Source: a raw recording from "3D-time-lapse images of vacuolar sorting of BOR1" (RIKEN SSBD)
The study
BOR1 is a plasma-membrane borate exporter. The authors ask whether the adaptor complexes AP-3 and AP-4 take part in its trafficking when boron supply changes, comparing wild-type controls with ap3 and ap4 subunit mutants.

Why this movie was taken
It is a wild-type control for the mutants. A living 4-day-old seedling (transgene in bor1-1) expresses BOR1-GFP from the BOR1 promoter with its 5'UTR, which carries boron-dependent translational control. It was moved from 0.5 to 100 uM boric acid at time 0, before the first frame. Root epidermis, single confocal plane, 23 C. Left: BOR1-GFP, grey. Right: same field, BOR1-GFP green, membrane and endocytosis dye (inferred to be FM4-64) magenta. Each panel is 160 um wide. Nominal times: 3, 15, 30, 45, 60, 75, 90, 105 and 120 min; frames 6 and 8 (75 and 105 min) are black placeholders. Frames are separate, refocused, unaligned snapshots, so single puncta cannot be followed. GFP settings were constant, without bleach correction; red settings were raised during the series, so magenta brightness cannot be compared between frames.

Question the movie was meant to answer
Do the amount and location of BOR1-GFP in wild-type root cells change over two hours after the shift to 100 uM boric acid, and if so how?

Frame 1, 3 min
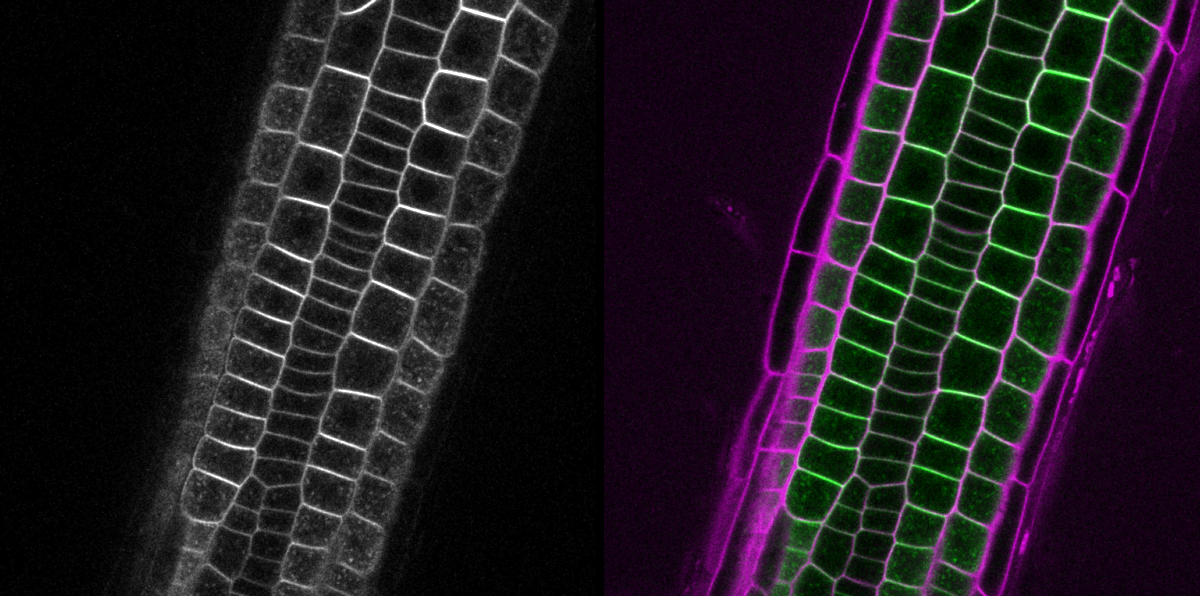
Epidermal cells in a growing root move boron inward using BOR1, a plasma-membrane exporter that loads borate toward the xylem. In earlier work, low boron keeps BOR1 abundant and polarised toward the stele. High boron triggers its ubiquitination, endocytosis and vacuolar degradation, while its 5'UTR reduces new translation, which protects the shoot from toxicity. Translational repression needs more boron than degradation does [PMC8136889], so the shift to 100 uM boric acid mainly tests removal of existing BOR1, and how far it also limits resupply is uncertain. The wild type sets the pace against which the AP-3 and AP-4 mutants can be judged.

At 3 min the cells still look much as low boron would leave them. BOR1-GFP is concentrated at the plasma membrane, most strongly on the end walls between cells of the files flanking the narrow central one, and more weakly on side walls and in the outer files. The stele-facing domain probably lies largely out of this grazing plane. Faint BOR1-GFP puncta are already present in the cytoplasm, especially in outer cells. They may be routine secretion, recycling or endocytosis, and cannot yet be attributed to boron. The membrane dye outlines cells with little visible internal labelling, consistent with brief uptake. The flanking, dye-outlined cells lacking obvious BOR1-GFP are probably lateral root cap.

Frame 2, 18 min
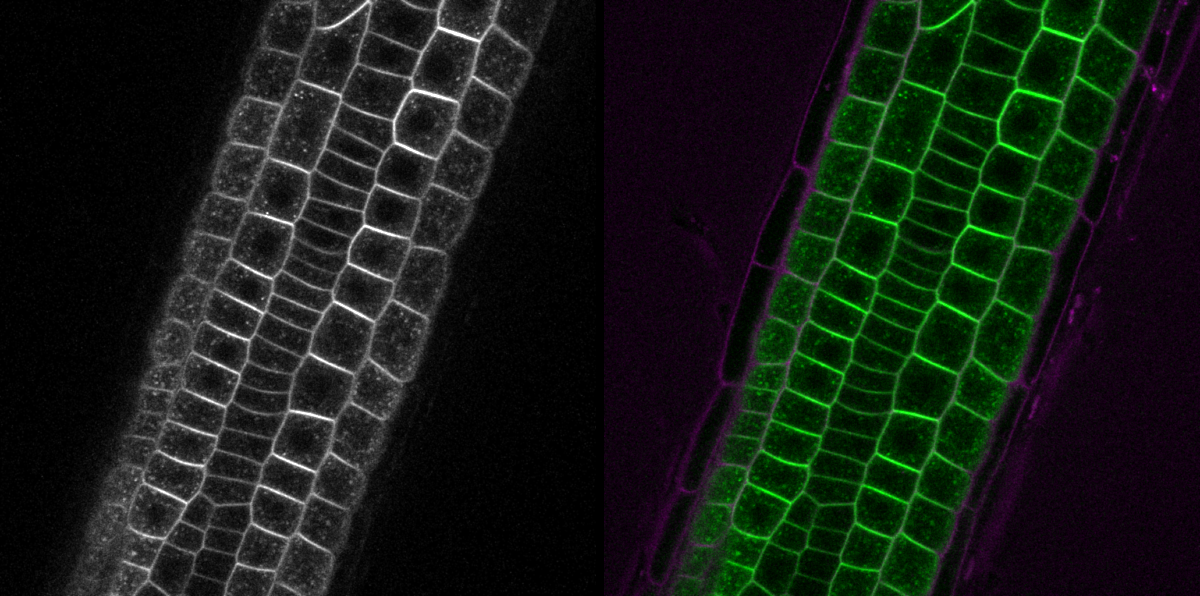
By about 15 min (the nominal time), the root cells have probably begun taking BOR1 in from the plasma membrane, but have depleted it there only slightly. BOR1-GFP still lines the end walls strongly, about a tenth weaker in one flanking file and nearly unchanged in the other. Cytoplasmic puncta are more numerous and distinct, both in the outer cells and in the files flanking the narrow one, where their density has at least doubled.

High boron is known to promote BOR1 ubiquitination, endocytosis and sorting through the trans-Golgi network/early endosome and multivesicular bodies toward the vacuole, so the puncta may be early cargo on that route. Newly made BOR1 or recycling vesicles could look the same, and the dye is too faint inside cells to identify the compartments.

The general cytoplasm is also slightly brighter, although the side walls bordering the narrow file are not, so refocusing may account for part of the rise; it is not evidence of new synthesis. So far the wild type suggests redistribution, with no net loss of BOR1.

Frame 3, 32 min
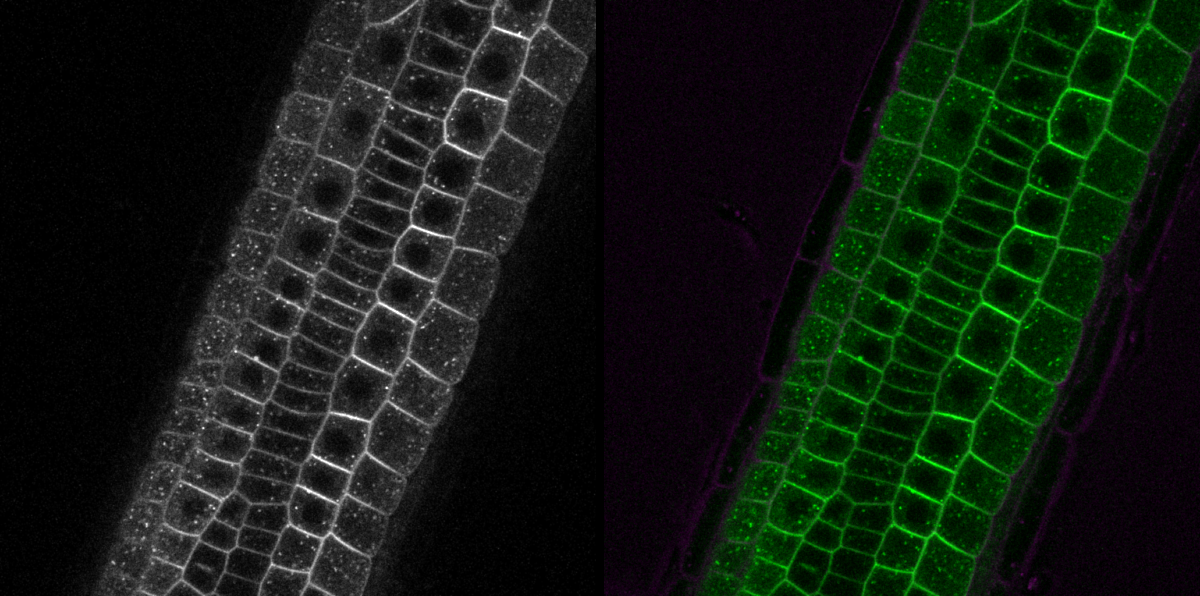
By about 30 min, the root cells hold more BOR1 in discrete internal compartments. The brightest BOR1-GFP puncta are brighter than at 15 min though no larger, staying about 0.65 um across, close to the limit of what this image resolves. They now appear in every file, including the narrow central one, where few were visible. This strengthens the case for boron-triggered endocytosis. More cargo per body would fit BOR1 gathering in the trans-Golgi network/early endosome and then multivesicular bodies, although the dye still does not identify them.

Plasma-membrane BOR1 is falling unevenly. End walls in one flanking file are down to roughly half to 60% of their starting signal, while those in the opposite file keep over 80%. The faster-losing file has gained no more puncta since 15 min, so its cargo may already be moving on. A slightly different or tilted focal plane could contribute, as nuclei, which exclude BOR1-GFP, are now more clearly sectioned. Sharper focus alone would not readily explain brighter puncta alongside dimmer walls.

The cells still contain plenty of BOR1-GFP, so internalisation seems to be running ahead of degradation; no vacuolar filling is evident.

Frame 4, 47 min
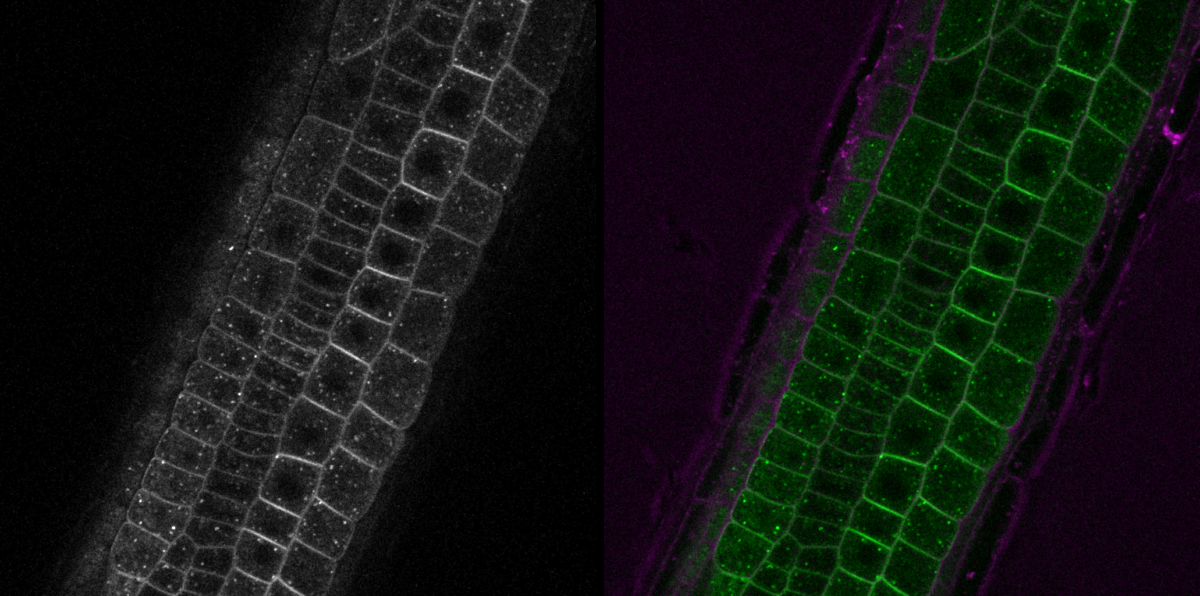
By about 45 min, the root cells are probably losing BOR1 from the plasma membrane faster than they replace it, and total BOR1 is probably falling, with mean tissue signal down by roughly a quarter since 30 min. BOR1-GFP has dimmed on most end and side walls and in the diffuse cytoplasm of most files, yet sharp puncta persist in every file, including the narrow central one. That pattern fits continued endocytosis, with some cargo now being degraded.

The file that began with strong end walls still keeps the most membrane BOR1, about half its starting signal against a fifth to a third in the opposite file, so clearance is gradual and uneven. Part of the unevenness is optical: the outer file on the weaker side is now hazy beneath root cap, and nuclei beside it are less clearly sectioned. Its apparent loss of puncta is therefore unreliable, and bleaching may add to the general dimming.

Dye-labelled bodies are now conspicuous near the root surface, helped by stronger dye detection in this frame, but mostly without matching BOR1-GFP, so they do not identify the BOR1 compartments. Vacuoles show no obvious GFP filling.

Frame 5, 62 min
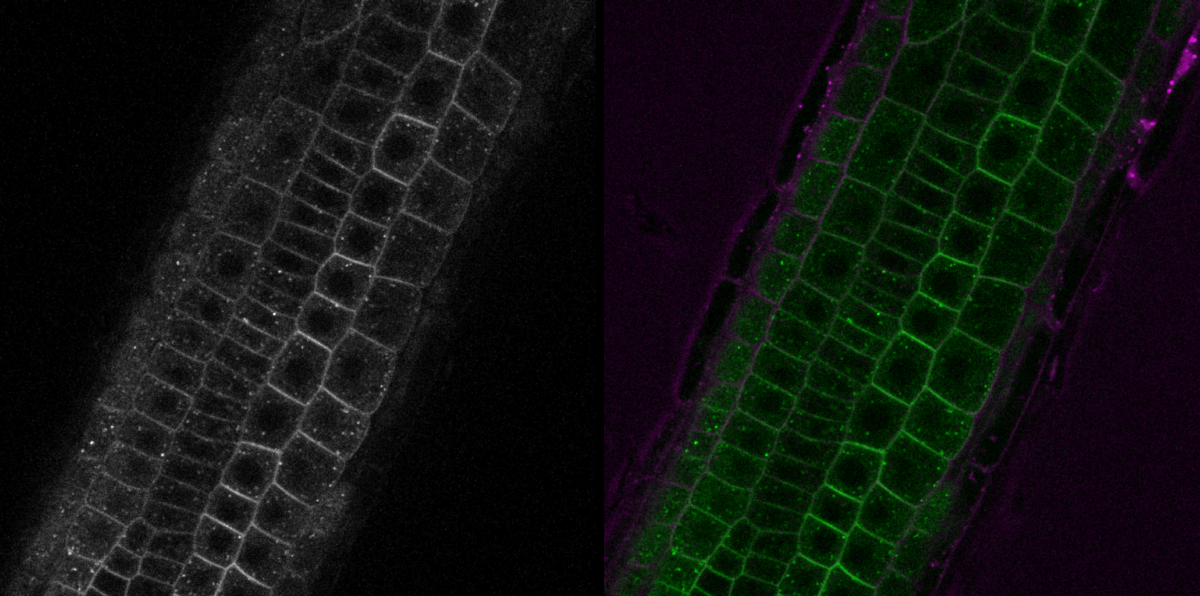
By about 60 min, the root cells seem to be clearing internal BOR1 as well as removing it from the plasma membrane. BOR1-GFP puncta are sparser and mostly fainter in several files, while end and side walls have dimmed only modestly. If this is real, compartments are now passing cargo on faster than endocytosis refills them, probably by multivesicular bodies delivering it to vacuoles. Vacuoles still show no GFP filling, but GFP can be lost quickly in their acidic, proteolytic lumen, so that does not exclude delivery.

Part of the drop is probably optical: nuclei are cut more centrally in the file outside the narrow one, leaving less puncta-rich cytoplasm in view. The strong-walled file, with nuclei sectioned at both times, also has fewer puncta, which favours some true loss, although bleaching remains possible.

The outermost file that was hazy at 45 min again shows puncta, confirming that its earlier loss was focal. Strong end walls persist, so wild-type clearance remains incomplete.

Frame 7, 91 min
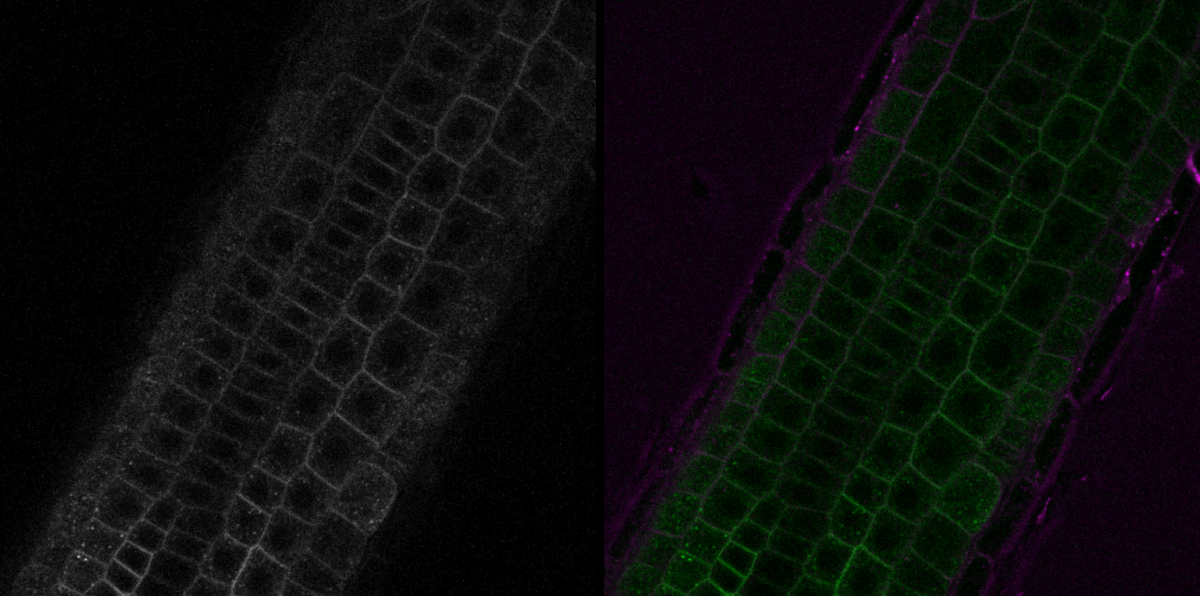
Between about 60 and 90 min, with no usable image at 75 min, the root cells have probably lost much of their remaining plasma-membrane BOR1. The file that had held out longest has lost about two thirds or more of its remaining end-wall BOR1-GFP, so these walls stand out less from the side walls and are now nearly as weak as those of the opposite flanking file. Puncta are sparse and faint in most files, so the lost membrane BOR1 has not simply accumulated in endosomes. This fits endocytosis followed by vacuolar degradation, though delivery is not seen directly and vacuoles show no GFP filling.

The size of the loss is uncertain: nuclei are sectioned across most files and the outer tissue is hazier, so a changed focal plane may hide puncta and dim the whole field, as may bleaching.

Clearance is still uneven. The smaller cells, probably nearer the tip, keep brighter walls and some puncta, perhaps because they make more BOR1 or clear it more slowly.

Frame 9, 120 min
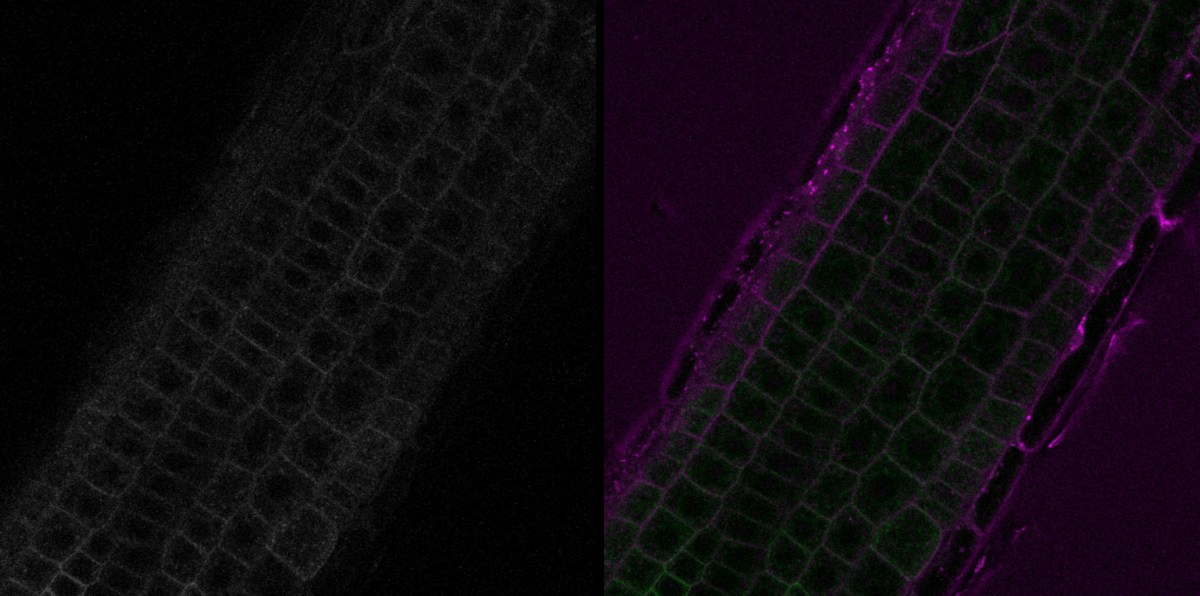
By about 120 min, the root cells have probably cleared most of the BOR1 they held at the start, inside as well as at the plasma membrane. BOR1-GFP is now faint on end and side walls; end walls in both flanking files, including the one that resisted longest, keep less than a tenth of their starting signal, and few distinct puncta remain. The dye still outlines these cells sharply and many nuclei are sectioned as before, so neither membrane loss nor gross defocus readily explains the drop. Bleaching and tissue depth could still exaggerate it.

Across the series, puncta rose by 30 min, held at 45 min while the membrane pool was already falling, then declined with it. That order fits endocytosis followed by vacuolar degradation; GFP never visibly fills vacuoles. Reduced translation may add to the loss, but it needs more boron than degradation does [PMC8136889], and nothing here reports it. Clearance remains incomplete: weak end-wall BOR1 persists, slightly stronger in the smaller tipward cells still in view.

Dye-filled bodies crowd the surface cells, probably root cap, largely without GFP, so they reveal dye uptake there rather than BOR1's route.

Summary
Root cells use BOR1 to export borate toward the xylem when boron is scarce. In earlier work, ample boron triggers BOR1 ubiquitination, endocytosis and vacuolar degradation, while still higher boron also lowers its translation through the 5'UTR [PMC8136889]. This protects the shoot from excess boron.

At 3 min after the shift to 100 uM, the epidermal cells still held BOR1-GFP mainly at the plasma membrane, strongest on end walls, with faint puncta inside. By 18 min puncta were more distinct, and by 32 min they were bright in every file while end walls on one side had dimmed to roughly half to 60%. By 47 min most membranes were weaker but puncta persisted. At 62 min puncta were sparser. By 91 min even the most persistent file had lost most of its membrane BOR1, and by 120 min only weak outlines and few puncta remained.

This order fits internalisation followed by degradation; reduced resupply may contribute, but probably less at this boron level. Vacuolar delivery and translation were not seen directly.

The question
Yes: in these wild-type cells BOR1-GFP changes in both location and amount. It shifts from mainly plasma membrane (3 min) to membrane plus abundant puncta (32 and 47 min), then declines in both places (91 and 120 min). Mean tissue signal ends near a fifth of its start, and end walls in the flanking files below a tenth.

The movie answers partly. The direction is clear, the dye still outlines the cells at 120 min, so the membranes remain, and the second wild-type series follows a very similar course. Two AP-4 mutant series imaged at the same times kept about 40 to 50% of their signal, which makes bleaching alone an unlikely cause if laser exposure was similar. The size and timing of the loss are uncertain because of refocusing and missing frames at 75 and 105 min. Without an unshifted control, the movie cannot prove that boron caused the change, or separate degradation from reduced synthesis.

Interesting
1. The two files flanking the narrow one start similarly, but one keeps only about a fifth to a third of its end-wall BOR1 at 47 min while the other keeps about half; by 120 min both are equally low. Clearance may differ in timing between files or with local boron exposure. Confidence is moderate for the difference, low for the cause, because tilt could contribute. Z-stacks of several roots with file-identity markers would test it.

2. In the two files flanking the narrow one, end walls start about two to three times as bright as side walls, but by 91 min the two are closer. BOR1 may be removed faster from end walls, or spread between domains. Confidence is moderate for the convergence, low for the cause. Photoconvertible BOR1, with and without endocytosis inhibition, could separate these.

3. The narrow file of short cells has about a third of its neighbours' end-wall BOR1 at 3 min, yet gains puncta by 32 min. It may be a hair-cell file, whose cells are already shorter in the meristem [PMC4688357], with lower expression but a working removal route. Confidence is moderate for the difference, low for identity. Hair and non-hair markers with a BOR1 transcriptional reporter would test this.

